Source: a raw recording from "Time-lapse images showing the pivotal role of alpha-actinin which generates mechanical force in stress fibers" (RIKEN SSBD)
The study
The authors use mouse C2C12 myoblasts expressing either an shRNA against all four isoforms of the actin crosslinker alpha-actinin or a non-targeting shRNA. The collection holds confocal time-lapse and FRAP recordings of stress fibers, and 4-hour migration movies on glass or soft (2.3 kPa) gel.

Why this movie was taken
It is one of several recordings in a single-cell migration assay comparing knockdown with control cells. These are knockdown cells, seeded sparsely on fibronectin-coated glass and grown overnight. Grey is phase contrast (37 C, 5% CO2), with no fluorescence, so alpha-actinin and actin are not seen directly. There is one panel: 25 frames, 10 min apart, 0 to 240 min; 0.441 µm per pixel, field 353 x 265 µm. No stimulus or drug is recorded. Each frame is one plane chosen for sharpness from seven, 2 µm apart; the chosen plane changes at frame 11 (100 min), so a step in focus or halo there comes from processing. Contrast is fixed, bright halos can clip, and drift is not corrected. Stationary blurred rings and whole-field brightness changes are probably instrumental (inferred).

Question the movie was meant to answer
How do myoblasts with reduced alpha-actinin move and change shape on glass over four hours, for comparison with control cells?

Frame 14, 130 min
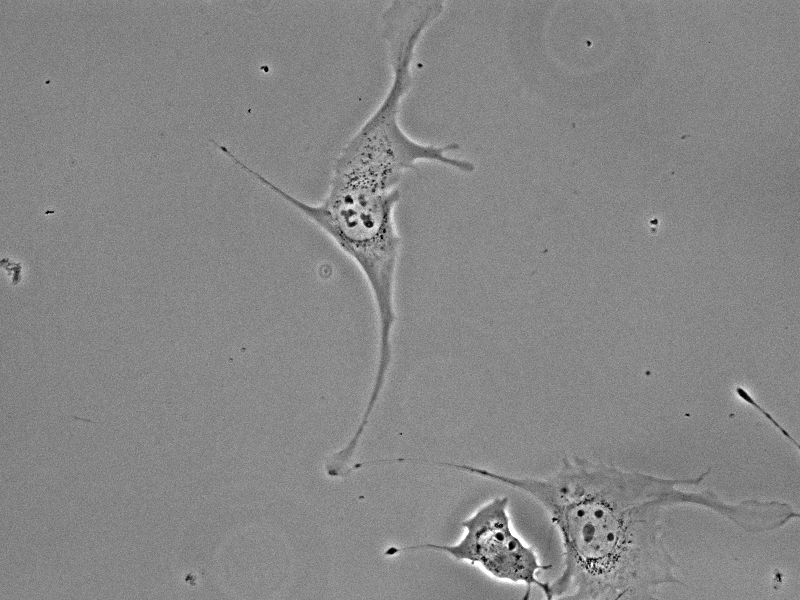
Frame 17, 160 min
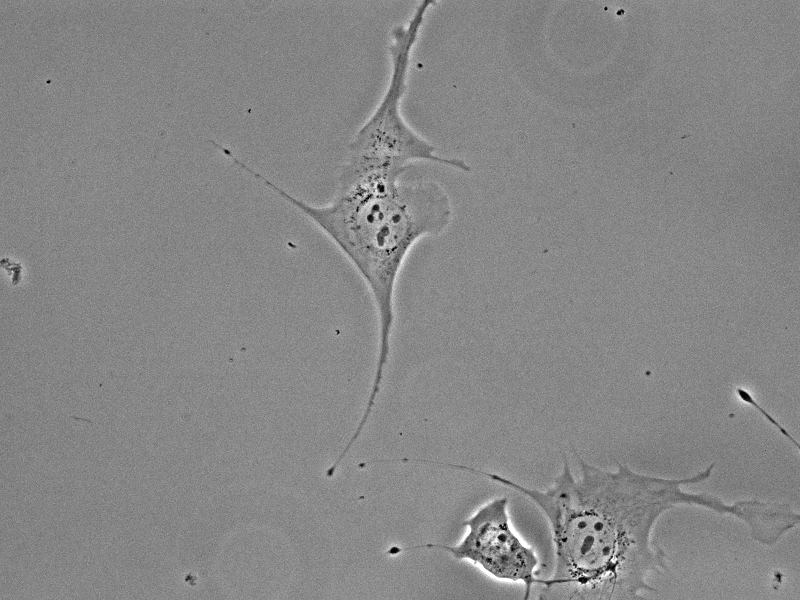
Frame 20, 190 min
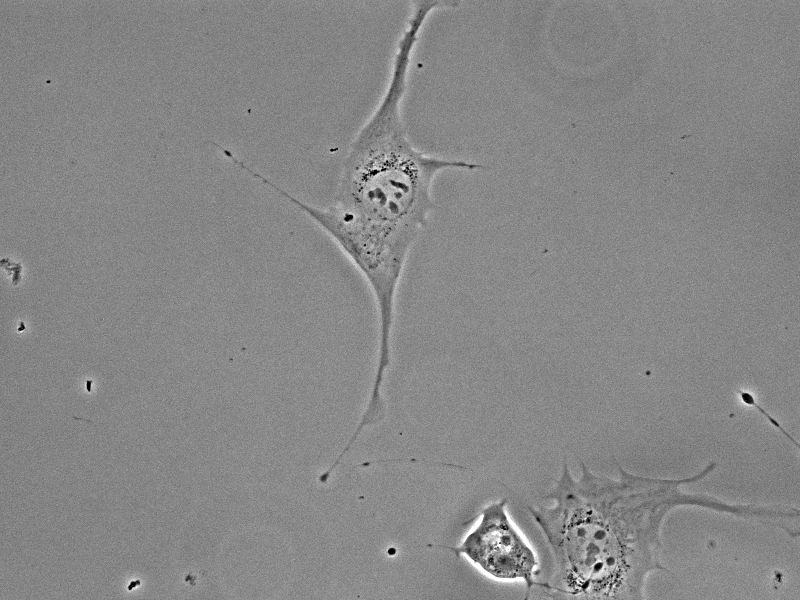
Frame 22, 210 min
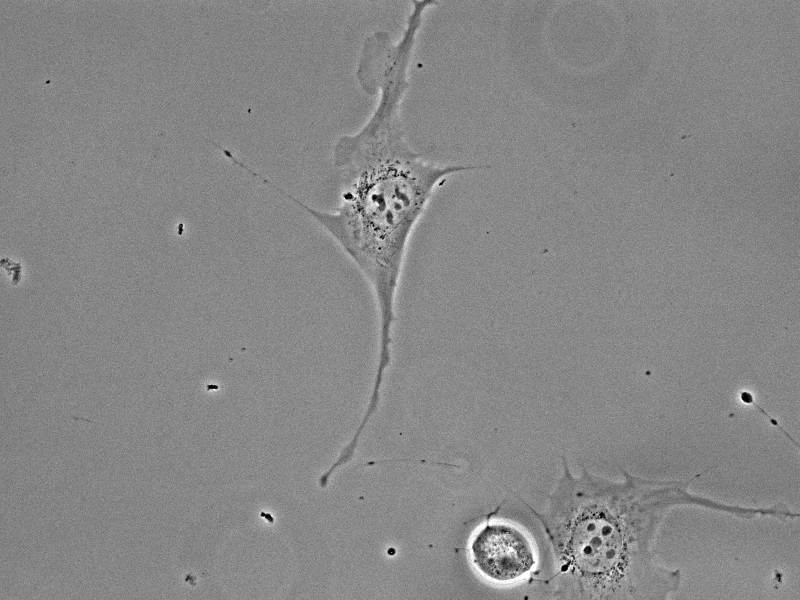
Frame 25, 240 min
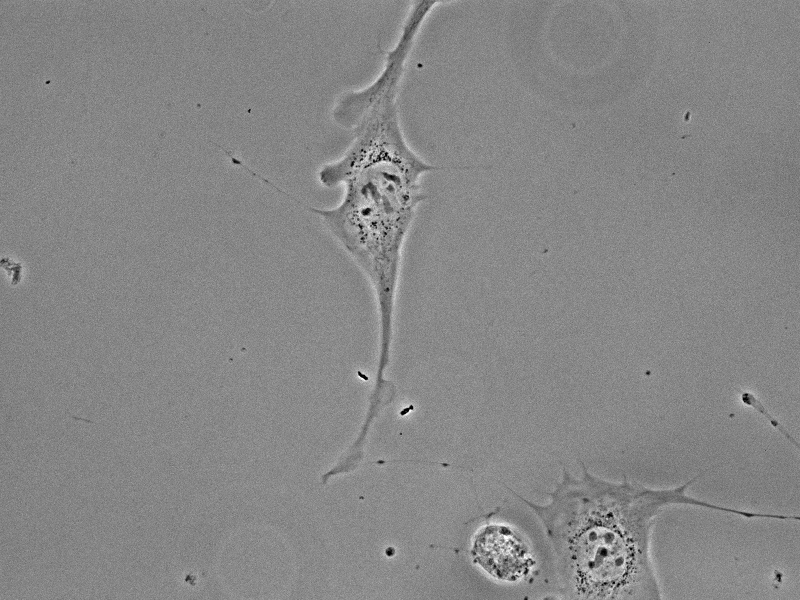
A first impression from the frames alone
Beads on apparently broken threads move toward the parent cell, the wrong way for simple recoil of a severed distal piece. Frames: both beads on the large cell's tail start moving toward its body at about 120 min, 60-70 min before the gap appears at 190 min, and keep moving after it. The bead nearer the cell travels roughly 24 µm by 240 min and the distal one roughly 10 µm, so their spacing about doubles, while debris on the glass stays put. The terminal bead of the upper cell's arm also moves a few µm toward that cell at 230-240 min, just as the strand appears to separate. Established: a fragment cut from the cell but held at its far end should recoil away from the cell. Inference: a membrane thread too thin to resolve still links beads and cell and pulls them in, or beads are transported along it. This corrects my earlier 'broken and recoiling' reading, because the visible gap need not be a real break.

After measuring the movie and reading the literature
Beads slide along cell threads, some merge
Small swellings on thin threads left by mouse muscle precursor cells creep toward the parent cell in three cases in this movie, but others move away and some merge, which fits swellings sliding along the thread better than the cell reeling the whole thread in; the driving force was not tested.

As a myoblast withdraws a tail it leaves a thin thread on the glass, often beaded. The first reader saw beads creep toward the parent cell although the thread looked broken, and suggested an unseen link reeling them in, or transport along the thread.

What could decide the cause, a membrane label, cutting or bleaching, and faster frames, does not exist for this phase movie. Cause is therefore untested.

The motion is real. Debris shows no common shift. On one tail the inner bead moves 24 µm cellward and the outer one 11.5 µm after first going 1.4 µm outward. Three of five moving objects in this movie go cellward and two go away, so direction is not a rule. Between 180 and 190 min the thread drops below detection in one stretch, while thread next to the beads stays detectable; a thinner link remains possible. On the upper cell's arm the end bead moves 5 µm, but the thread is still detected on both sides at 240 min, so the reported separation is not confirmed.

On the arm, one of one, the end bead moves past fixed neighbours on an unbroken thread: sliding, not a tug on the thread. On the tail, one of one, the inner bead meets a swelling moving the other way and the joint object is darker. An earlier tail bead moved away from its cell and merged. A faint spot between beads and cell keeps its place, perhaps an anchor.

Several results weaken this. The swelling's centroid moves only 2.4 µm, its peak is not monotonic, and a floating object disturbs 210 min. The arm bead gains no darkness, so no merger is shown there. Merged beads elsewhere are darker than either part but do not equal the sum. The fixed spot is above 95% but not 99% of background windows. The 110-140 min step may be the upper cell pulling and releasing the tip.

Among four independent other fields, beads move in two: a knockdown thread with one merger, then outward motion of the severed piece, and a control with one bead moving away. None repeats cellward motion across a gap. Nothing ties this to alpha-actinin.

Processing is an unlikely source: the frames are single planes, not projections; the plane change is at 100 min, before the motion; debris is steady. Averaging was used only for gap and spot tests. Plane choice and the field edge could hide faint thread.

Sliding and coalescing puncta on retraction fibres are in print (PMC9950420). What is left is one larger-scale example with net cellward motion. The primary paper was not found.

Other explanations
1. Whole thread reeled in by the cell through a sub-resolution link: about 15% for late motion. For: both tail beads go cellward; residual thread signal nearer the cell in f20-22. Against: the intervening swelling goes the other way, fixed spot, no thread in averaged gap; on the arm the neighbours do not move although the thread is intact. A thinner link cannot be excluded.
2. Motor- or actin-driven transport along the thread: about 15%. Same geometry as the preferred reading; both directions are seen, but there is no marker, so it is poorly separated from passive sliding.
3. Passive stretch or release at f12-15: about 45% for that step only. The upper cell's process reaches the tail tip at f13-14 and then leaves.
4. Simple outward recoil of a distal piece: under 5% for this tail (wrong direction), but it fits KD _9 after its break.
5. Drift, focus change (f11) or object swap creating the motion: under 3%.

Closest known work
Nearest opened: PMC9950420 (passages). It states that small puncta 'could move along the retraction fibers and coalesce', and that swellings on membrane tubes after a tension jump can move along the tube. Same: sliding and merging. Different: fluorescent, smaller puncta; not myoblasts. Left as new: larger phase-dark swellings and net cellward motion beside a visible gap, 1 thread.
PMC7617726 (opened, passages): review; tension-driven pearling, and broken retraction fibres pearling into 50-250 nm beads. 
PMC11347286 (opened, passages): group review, no overlap in passages read.
Not opened, abstracts only: PMC11900186 (tension-driven bulging of retraction fibres), PMC6334941 (theory of bodies moving in tethers), PMC7018976 (theory of beaded nanotubes).

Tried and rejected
Drift and focus: no common debris shift. Uniform stretch of the whole thread in f16-19: the swelling's peak is still (118-119 px) while the bead goes from 60 to 66 px, but its centroid creeps outward by 2.7 px. Mass summed along the whole tail was erratic and is not used. KD _10 as a separate repeat: same thread as KD _9. Kymograph paths in KD _10 and KD 0203_9 missed the threads: no evidence either way. NT_3 free fragment: no detections. Arm 'separation': not found. Earlier wording that the arm bead merged, and 'already known' novelty, dropped: no mass gain on the arm; cellward motion at a gap was not found in the passages read.

